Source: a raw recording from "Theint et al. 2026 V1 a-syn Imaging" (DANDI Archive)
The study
Lewy body dementias involve alpha-synuclein aggregates in cortical neurons and impaired visual perception. The authors injected primary visual cortex (V1) of Thy1-jRGECO1a mice with alpha-synuclein pre-formed fibrils, which seed aggregates, or a control solution, and imaged the awake mice through a cranial window over the following months, both without a stimulus and during drifting gratings.

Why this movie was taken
It is one of many recordings collected to compare neuronal activity between treatments and over time. It shows spontaneous activity in front of a black screen, 4 months after injection; the file does not give this mouse's treatment. Two-photon imaging, upper layers of V1, head-fixed. jRGECO1a brightens in neurons and their processes when they fire; it does not report aggregates. Left: fluorescence. Right: the same field as dF/F against each pixel's 30th percentile in this clip, 0% (black) to +60% (white), smoothed; faint flickering grain is photon noise. Pixels 1.1 µm. The clip is 600 of 3000 raw frames (10 per s), 4 averaged per frame: 150 frames, 0.4 s apart, 0 to 59.6 s. Frames are rigidly aligned; motion in depth remains and bleaching is uncorrected. It was not chosen for its content and may be uneventful.

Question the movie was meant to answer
Which neurons or processes in this field change in brightness without a visual stimulus, how often, and are any changes shared between them?

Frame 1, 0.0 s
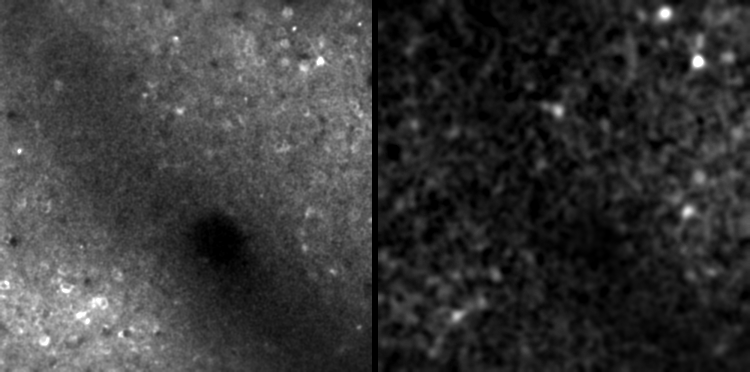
This is the upper-layer circuit of mouse V1. Excitatory neurons carrying Thy1-driven jRGECO1a sit among a dense neuropil of dendrites and axons, fed by blood vessels. When a neuron spikes, calcium enters through voltage-gated channels, binds the indicator and brightens it. The signal is brief: in published Thy1-jRGECO1a lines it halves in roughly 0.1 to 0.2 s (PMC6181368), so a single short burst should be largely gone within one or two of these frames. With only a black screen ahead, activity should come mainly from recurrent cortical input, thalamic drive and the animal's arousal or movement. The experiment asks whether alpha-synuclein seeding alters such firing, but this mouse's treatment is unknown and aggregates are invisible here.

Labelled cells cluster on both sides of a dark diagonal band, probably the shadow of an overlying surface vessel, with its darkest patch perhaps a vessel turning downward. Several cells beside it are rings, as expected when the indicator is kept out of the nucleus.

The network is sparsely active at this moment: two compact spots on one side of the band are far above their own baselines, a few others are weaker, and across the band an elongated patch, possibly a soma with a dendrite, is modestly raised. One frame cannot show whether these began together.

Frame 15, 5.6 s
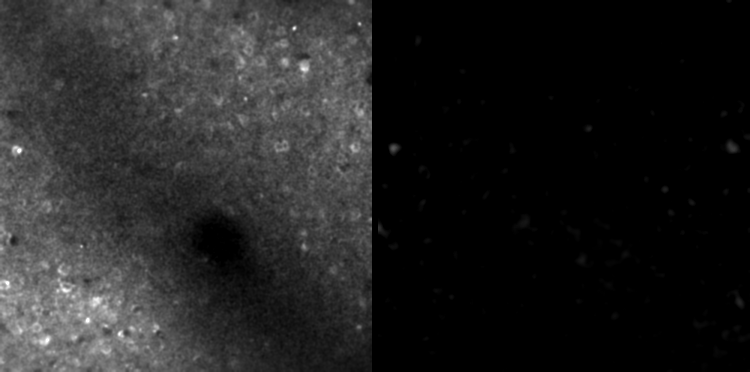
The neurons fire as a sparse, changing cast, and the strongest early activity is repeated rather than one decaying burst. The two cells brightest at the start dip and flare again, one at 1.2 s and the other at 1.6 s. By then neuropil is about 10% above its usual level across the field and several neighbours on that side of the band are raised with them. Renewed firing, perhaps under shared input, explains this better than calcium clearing. Focus could add to it, because fine structure in these first 2 s differs somewhat from afterwards, and one cell's ring almost disappears as it fades.

Mostly different cells follow. Two others on that side are bright together at 3.6 s and weak or gone by 4.8 s, when one edge cell on each side of the band is active at once; a single coincidence cannot show shared drive.

By 5.6 s almost the whole field has dropped within 0.4 s to about 9% below its usual level. Tiny steady puncta do not dim with it, so weaker excitation or more overlying blood is unlikely. With an indicator this fast, a real lull in neuropil activity is plausible, though a depth shift is not excluded.

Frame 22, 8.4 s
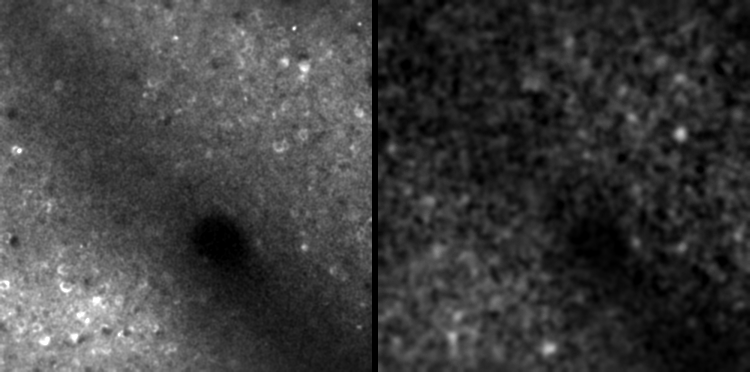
The circuit goes on firing sparsely, with the active cast turning over in about a second. The general drop lifts between 6.0 and 6.4 s. The edge cell on the cluster side, a ring beside a steady bright punctum, brightens while the field is still low, so its rise probably reflects firing. The edge cell across the band had sunk to its surroundings by 6.0 s and is strong again at 6.4 s, so it probably fired anew rather than keeping a residue. Both are weak by 7.2 s, and their second overlap hints at shared drive without establishing it.

Other somata follow, on both sides. One near the densely labelled cluster strengthens from 7.2 to 7.6 s and has faded by 8.0 s. Another across the band is raised at 6.4 s, not at 7.2 s, then again at 7.6 and 8.0 s, possibly two bursts.

At 8.4 s neuropil rises about 8% on both sides, most around the cluster, just after a partial dip. Only a few somata stand out modestly above it, so shared input to axons and dendrites is plausible, although some depth motion could contribute.

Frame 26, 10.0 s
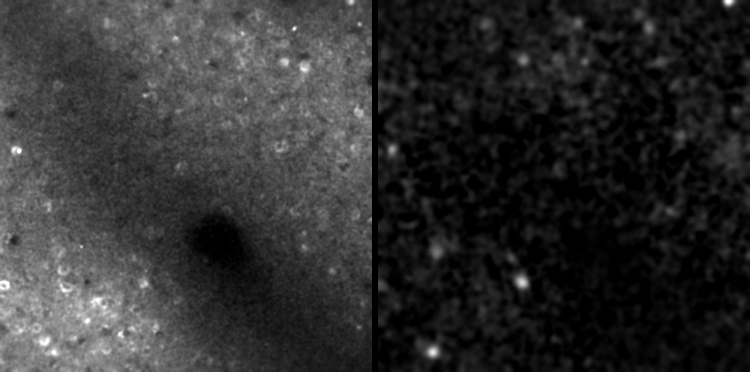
The circuit moves from a brief field-wide rise to staggered firing of single neurons, mainly in and around the densely labelled cluster. The neuropil falls back from 8.8 s and keeps sinking, while somata still peak well above it, which makes firing more likely than a shared disturbance for those cells.

The peaks come one after another. One neuron above the cluster is active at 8.8 and 9.2 s and modestly raised again at 10.0 s; a cluster cell peaks at 9.2 s and is already weaker at 9.6 s. The edge cell beside the steady punctum flickers, strongest at 9.6 s. In the same frame the strongest event so far appears abruptly: a neuron across the band, partly cut off by the frame's edge, roughly doubles its brightness and is still high at 10.0 s. Otherwise the staggering gives little evidence for a common trigger.

By 10.0 s a neuron beside the band is strong, after a faint rise at 8.8 s. Small spots leading to it at 9.2 s may be its dendrite, or a neighbour's process.

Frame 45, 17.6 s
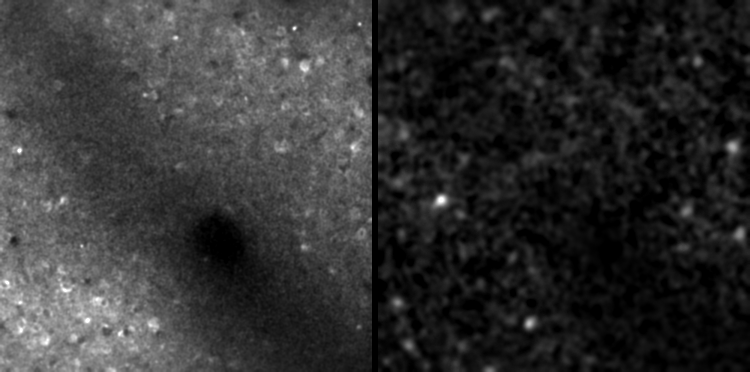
The network falls quiet, then two neurons across the band fire together, the clearest joint burst so far. Neuropil drops by 10.4 s and reaches about 9% below its usual level at 10.8 s, with almost no cell standing out. At 11.2 s two neurons across the band flare, the stronger for a single frame. Then two others there, about 67 µm apart, brighten within the same 0.4 s by 12.8 s, peak together at 13.2 s and are weak by 13.6 to 14.0 s. A faint outline of the brighter one stays in place afterwards and neuropil changes only modestly, so shared input fits better than tissue movement, though one coincidence cannot prove a link. The brighter one lies beside a cell that flared at 11.2 s and is now dim, so adjacent neurons need not peak together.

The edge cell beside the steady punctum is raised at 13.6, 15.2 and 16.0 to 16.4 s, dipping between, so it fires repeatedly. Neuropil keeps fluctuating; at 16.0 s it rises around the cluster while sinking across the band, so some swings are local. By 17.6 s the edge cell is quiet and scattered somata on both sides are raised.

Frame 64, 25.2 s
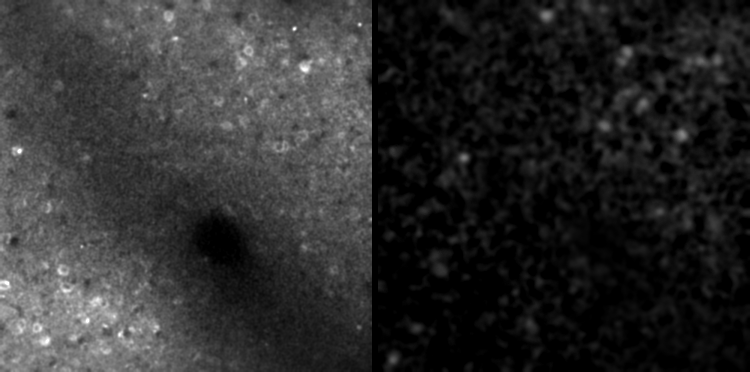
The neurons keep firing in brief, mostly separate bursts, with one frame of wider recruitment. At 18.4 s about five cells or small spots across the band stand out together while neuropil is near its usual level; one has been active since 17.6 s, and most have gone or weakened by 18.8 s. Shared input is possible, but several are small and last one frame. The neuron cut off by the frame's edge across the band is then bright from 18.8 to 19.6 s, longer than one short burst should last.

Neuropil rises on both sides at 20.0 s, sinks in steps from 20.4 s and is about 10% below its usual level at 21.6 s, the third deep low after 5.6 and 10.8 s. It recovers within 0.4 s. The cells and vessel shadow remain recognizable and steady puncta do not follow the swing, so a real lull is at least as plausible as displacement.

At 23.6 s several somata flare. One at the cluster side's outer edge stays intense at 24.0 s, then fades to a ring in the same place, which indicates a burst. By 25.2 s the cluster side is quiet and several somata across the band are modestly raised.

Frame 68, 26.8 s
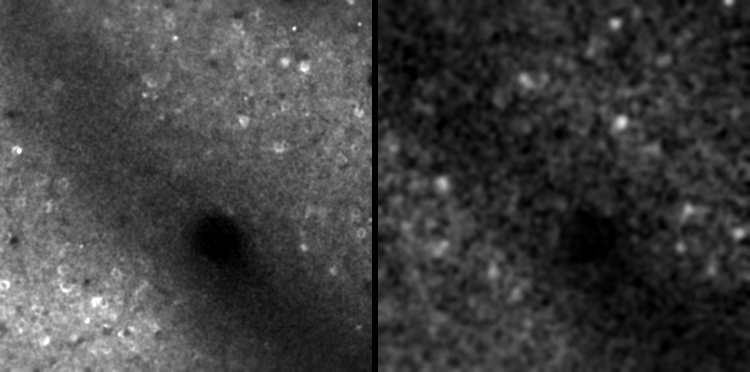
The cluster side, quiet at 25.2 s, resumes firing through single neurons in turn before neuropil peaks. The outer-edge cell that flared at 24.0 s brightens again by 25.6 s, stays strong at 26.0 s and fades by 26.4 s, while a cluster neighbour joins it only at 26.0 s. The other edge cell, the ring beside the steady punctum, flares at 26.4 s and is weak by 26.8 s. Both keep their outlines throughout, so short bursts are the likeliest cause.

Across the band, a neuron also rises sharply at 26.4 s and is still raised at 26.8 s. It is one of the two that fired together at 13.2 s, this time without its partner. It shares an onset with the second edge cell only roughly, which is thin evidence for common drive.

By 26.8 s neuropil is up about 9%, slightly more around the cluster, and scattered somata stand out on both sides. Shared input could raise axons, dendrites and some cells together. A newly raised pair across the band has diffuse outlines, so focus may partly explain it.

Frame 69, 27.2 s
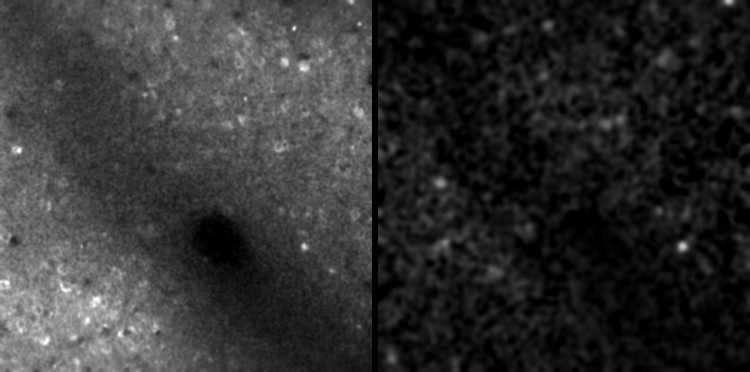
The broad rise ends: within 0.4 s neuropil falls on both sides of the band, from about 9% to about 2% above its usual level. This is a return toward baseline, not a silence, and falls of this size have been frequent. Because jRGECO1a signals in such mice halve in 0.1 to 0.2 s (PMC6181368), shared input that stops could produce it, so its speed alone does not point to brain displacement.

The pair that rose across the band by 26.8 s falls to background, and the neuron that flared at 26.4 s is nearly back to baseline, as calcium clearance would predict, although lost focus could add to either.

Against this fall, a compact spot beyond the vessel patch brightens clearly after a weaker rise at 26.4 to 26.8 s. It is only about half a soma wide, so it may be a process or the edge of a cell, and firing and improving focus cannot be separated. The neuron cut off by the frame's edge across the band becomes bright, while one on the cluster side remains above its surroundings. These few signals give no good evidence of shared activation.

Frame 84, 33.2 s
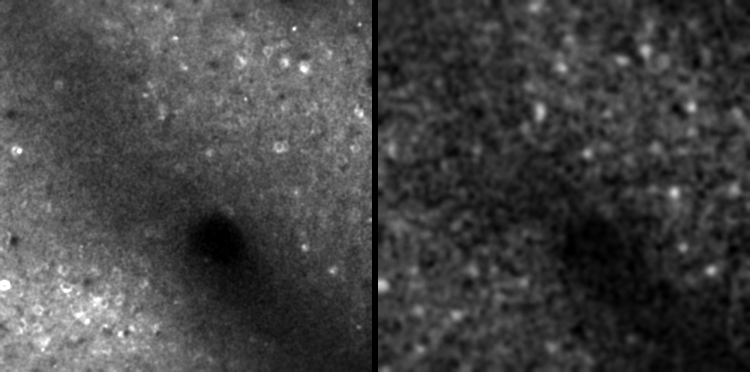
The neurons fire strongly and then go quiet for several seconds. At 27.6 s a soma beside the band on the cluster side flares together with thin processes running from it, probably its dendrites, and is much dimmer by 28.0 s. At 28.4 s two cells across the band, about 70 µm apart, brighten together, the stronger still high at 28.8 s, while two adjacent cells at the cluster side's outer edge are also raised. Neuropil is 7 to 9% up, so shared drive is plausible. The compact spot beyond the vessel patch stays bright until about 28.4 s, too long for one short burst.

Between 28.8 and 29.6 s neuropil falls below its usual level, then stays slightly low until 32.4 s, mostly by a few percent. Hardly any cell stands out, except one across the band at 31.6 and 32.0 s. Reduced network drive fits this quiet spell.

By 33.2 s neuropil makes its largest rise so far, about 11% above its usual level on both sides, yet no soma climbs far above it. The shared signal may therefore come mainly from axons and dendrites rather than strong firing of the visible cells; focus change is a weaker alternative.

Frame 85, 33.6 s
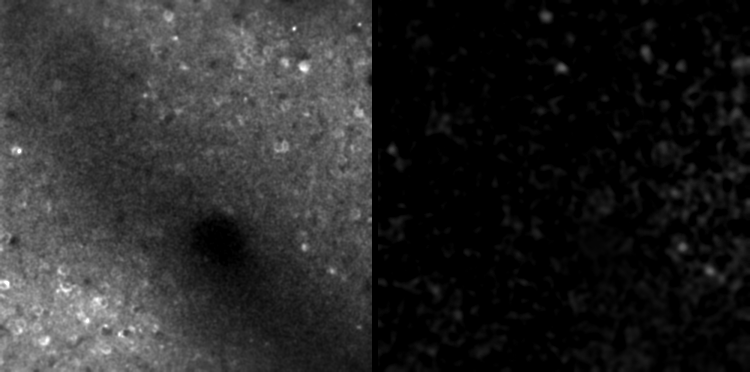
The broad rise collapses within 0.4 s, from about 11% above to 3% below the usual level, the largest single fall so far. Neuropil and the modestly raised somata drop together, almost equally on the two sides of the band. A fast indicator leaves little residue 0.4 s after input stops, so the lack of lingering signal does not argue against a brief shared excitation that has ended. Small steady puncta do not follow these swings, which counts against weaker excitation or a change in overlying blood. A depth shift is not excluded, since an elongated soma across the band loses its outline along with its signal.

Neuropil toward the far edge beyond the vessel patch keeps a faint signal. Two somata across the band and two spots beyond the vessel patch stay weakly above their surroundings, through continued firing or imperfect focus. Another cell stands out at the outer edge across the band as its ring becomes clear.

As at 26.8 to 27.2 s, a broad rise ends in an abrupt drop, perhaps set by arousal or bouts of animal movement, neither of which is measured here.

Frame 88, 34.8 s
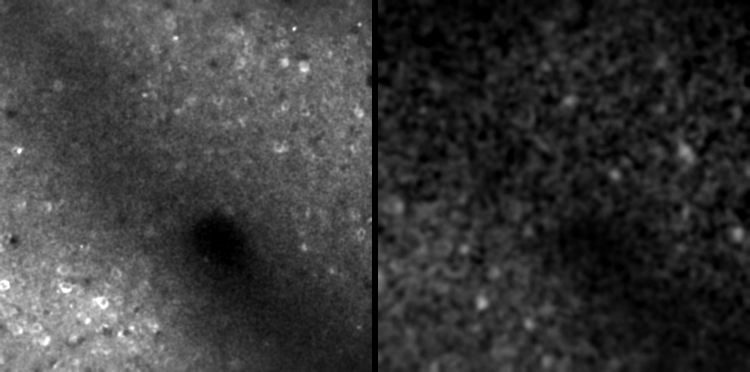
The network signal recovers almost at once from the sudden low, and the cluster-side neurons then brighten in turn. Neuropil returns across most of the field by 34.0 s, so the low lasted well under a second. Such a short pause fits a brief lull in shared input as well as tissue movement.

One neuron at the lower edge of the cluster is raised at 34.0 s, peaks at 34.4 s and is back near its surroundings by 34.8 s, a time course suggesting a short burst. As it fades, a neighbouring ring-shaped cell becomes the strongest on that side; its outline also sharpens, as it would when its cytoplasm brightens, though focus may add to its rise. Two neurons above the cluster are raised together at 34.4 s, but only one remains weakly raised at 34.8 s.

Beyond the vessel patch, one of the two residual spots holds until 34.4 s before fading. By 34.8 s neuropil is about 9% up around the cluster and 4% across the band, where a few somata are modestly raised. Local shared input is plausible; tissue tilt is not excluded.

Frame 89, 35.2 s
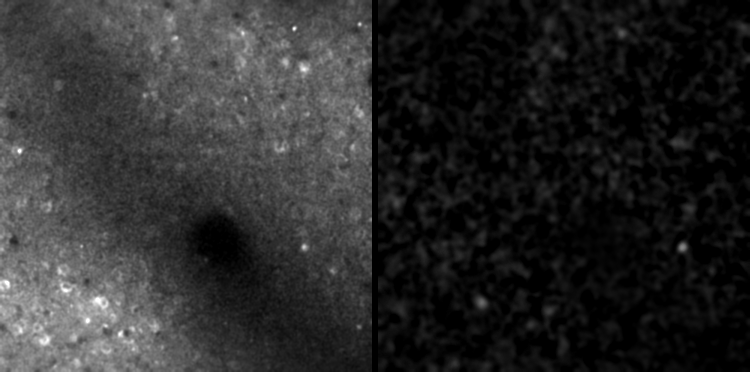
The shared signal drops abruptly again, only about 1.6 s after the last fall: within 0.4 s neuropil returns from about 6% above its usual level to that level on both sides of the band. It falls roughly twice as far around the cluster, where it had risen more. This is the loss of a partly local rise rather than a silence, and with so fast an indicator the end of shared input could produce it. Several somata lose their raised signal at the same time, including a ring at the outer edge across the band. Two falls so close together could belong to one bout of arousal or movement, though neither is measured.

The compact spot beyond the vessel patch is now the strongest signal in the field. It has been raised on and off for about 2 s and is only about half a soma wide, so a process, repeated firing or changing focus are all possible, and a new burst is not secure. The ring-shaped cluster neuron remains raised but weaker. Its neighbours fade almost to background, leaving no evidence that these two distant structures were driven together.

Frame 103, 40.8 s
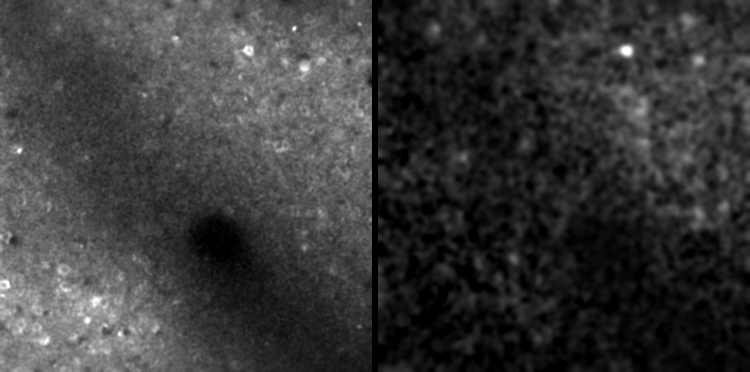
The neurons fire one or two at a time while neuropil swings through three deep lows. Both signals bright at 35.2 s are fading by 36.0 s, while another soma beside the band is up. Neuropil falls about 7% below its usual level at 36.8 s and about 10% at 39.2 and 40.4 s, recovering partly between. Cells stay recognizable and steady puncta do not dim consistently, so reduced network drive is plausible in these lows; a depth shift is not excluded.

Two adjacent somata at the cluster side's outer edge are raised at 38.0 s and not at 38.8 s; only one returns, much stronger, by 39.6 to 40.0 s, so it probably fired two bursts. At 40.0 s the neuron cut off by the frame's edge across the band also flares. Elsewhere across the band a ring-shaped cell is raised alone at 38.4 and 38.8 s, and a close neighbour is intense only at 40.8 s. Neighbours thus often fire separately.

Between 40.4 and 40.8 s neuropil leaps by about 20 percentage points across the band and 12 around the cluster, as that neighbour fills its ring and an adjoining process brightens. Shared input, strongest across the band, is the likeliest cause, with focus a possible contributor.

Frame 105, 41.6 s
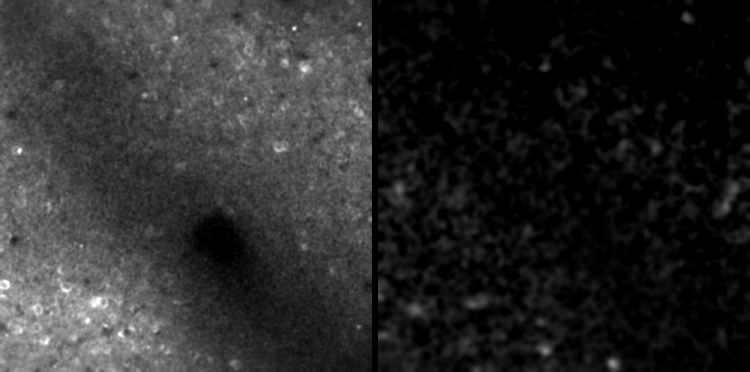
The broad rise across the band collapses in two steps while the cluster side hardly changes. Neuropil across the band goes from about 10% above its usual level at 40.8 s to 3% above at 41.2 s and 4% below at 41.6 s. A regional input ending there would produce this pattern; a tilt of the tissue is the main alternative, as some cell rings, including the double ring, change in clarity.

The intense neuron of 40.8 s is back to a faint ring in the same place by 41.2 s. Calcium in these mice clears from the signal fast enough for that, and the surviving ring shows the cell had not left the image, so its peak was very probably a burst.

At 41.2 s three other somata across the band stand out, alongside one on the cluster side near the band. They could have fired briefly, and by 41.6 s all are weaker or gone, with only an elongated faint patch lying near the outermost of the three. Brightening together while neuropil was already falling, they need not share its drive, and one such coincidence is poor evidence of a link.

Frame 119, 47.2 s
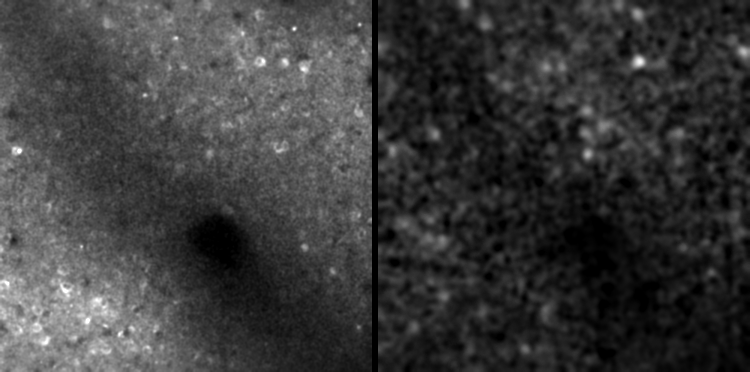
The neurons keep firing singly through the deepest low so far and two broad rises about 3 s apart. A compact spot beyond the vessel patch is intense at 42.4 s and again at 44.8 s, each for one frame. It lies about 13 µm from the spot that was raised at 27 and 35 s, and the two rarely brighten together: this one appears as neuropil falls, the other mostly when neuropil is high. Structures passing through focus could do this, so firing is not secure here.

Neuropil sinks to about 11% below its usual level at 42.8 s. At 44.0 s a ring-shaped cell across the band flares strongly and returns to a faint ring in the same place, a clear burst; it is one of the pair that fired together at 13.2 s. Neuropil rises on both sides at 44.4 s and has fallen by 44.8 s. In the following low, a neuron at the cluster side's lower edge is raised at 45.6 and 46.0 s, and the edge ring beside the steady punctum at 46.4 and 46.8 s, making bursts likely.

By 47.2 s neuropil is up about 7%, and the cell of 44.0 s fires again, more weakly. Shared input could recruit it and several small spots beside the band, though focus may inflate the grouping.

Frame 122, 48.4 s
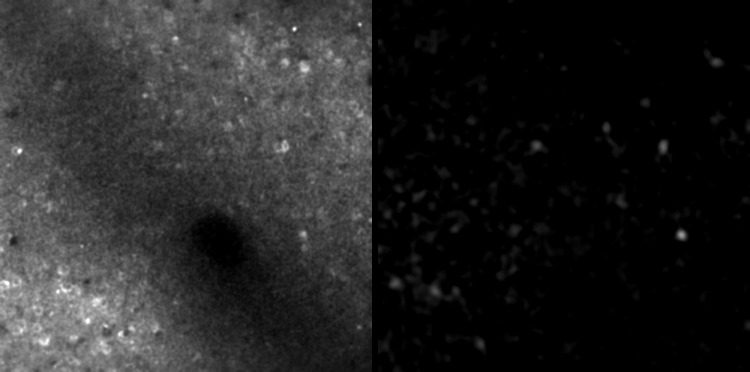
The broad rise passes into another field-wide drop, within which neurons across the band peak in turn. The soma strongest at 47.2 s is still raised at 47.6 s, now with a close neighbour. By 48.0 s it is back to a faint ring in place, as a short burst predicts. A soma near the vessel patch flares only at 47.6 s, its outline appearing and fading with its signal, so for a cell so dim at rest burst and depth shift cannot be separated. Another, nearer the band, peaks at 48.0 s.

Neuropil sinks first across the band, at 48.0 s, and by 48.4 s the whole field is about 5 to 8% below its usual level, least around the cluster. Steady puncta do not dim, so weaker excitation is unlikely; a lull in shared input is plausible, and tilt is not excluded.

The compact spot beyond the vessel patch that appeared at 42.4 and 44.8 s stands out again just as neuropil falls, while the spot beside it dims. This repeated exchange strengthens the suspicion that focus contributes to its flares. The double ring brightens too, but its shape has changed, so neither is secure evidence of firing or shared drive.

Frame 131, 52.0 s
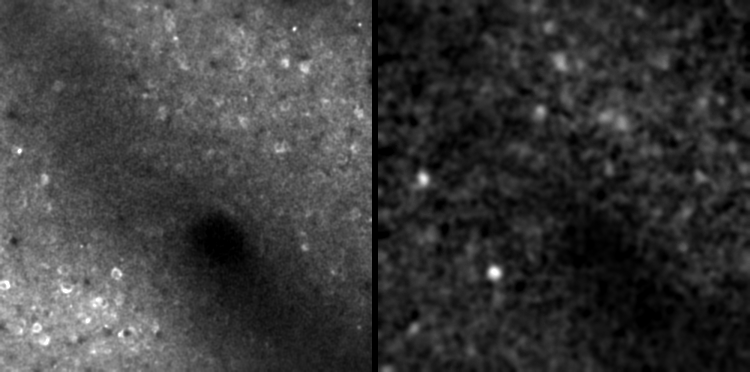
The neurons go through another broad rise and fall, with single cells firing at different points in the cycle. Neuropil recovers partly at 48.8 s and is up by 49.6 s, when many somata across the band stand out, along with a ring-shaped cell at the cluster side's outer edge. That cell stays visible but has lost its rise by 50.4 s, so a short burst is likely.

As the field drops at 50.4 s, a soma across the band brightens and leaves a faint trace at 50.8 s, when the cluster-side edge ring beside the steady punctum flares alone, as it did at 46.4 s. Both rise against the low, making firing more likely than a shared disturbance.

At 51.2 s neuropil is up almost evenly with hardly any soma standing out, so the field-wide signal need not come from visible cells firing together. By 51.6 s a ring-shaped cluster-side neuron is intense, and it is still so at 52.0 s. Its faint ring was already in place at 51.2 s, so this is probably a burst. A second cluster-side soma joins only at 52.0 s, without an earlier outline, and is less secure, as are the diffuse patches across the band.

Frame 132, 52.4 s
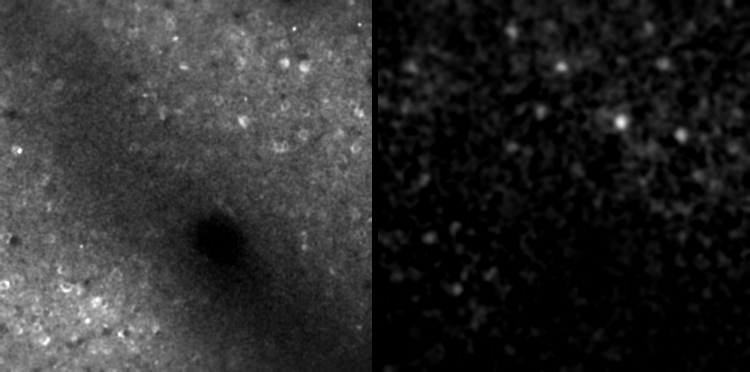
Another drop ends the broad rise within 0.4 s. This time neuropil falls furthest on the cluster side, to about 3% below its usual level, while faint signal persists across the band. Around 41.6 and 48.4 s the lower level was across the band, so whatever drives these swings is not spatially fixed; changing regional input and changing tissue tilt both remain possible.

The two cluster-side neurons that were intense at 52.0 s lose their signal. The ring-shaped one is still there as a dim ring, so its burst has simply ended: an indicator that halves in 0.1 to 0.2 s (PMC6181368) need leave little residue after 0.4 s. The second leaves hardly any outline, so focus cannot be excluded for it.

Across the band, a soma lying in one of the earlier diffuse patches becomes compact and strong against the falling neuropil. It is the cell that fired at 13.2 and 26.4 s, and its elongated body was already faintly visible, so another burst is likely. Another raised cell nearby has just become a clear ring, and the double ring has sharpened, so focus could explain part of this grouping. It is weak evidence for shared drive.

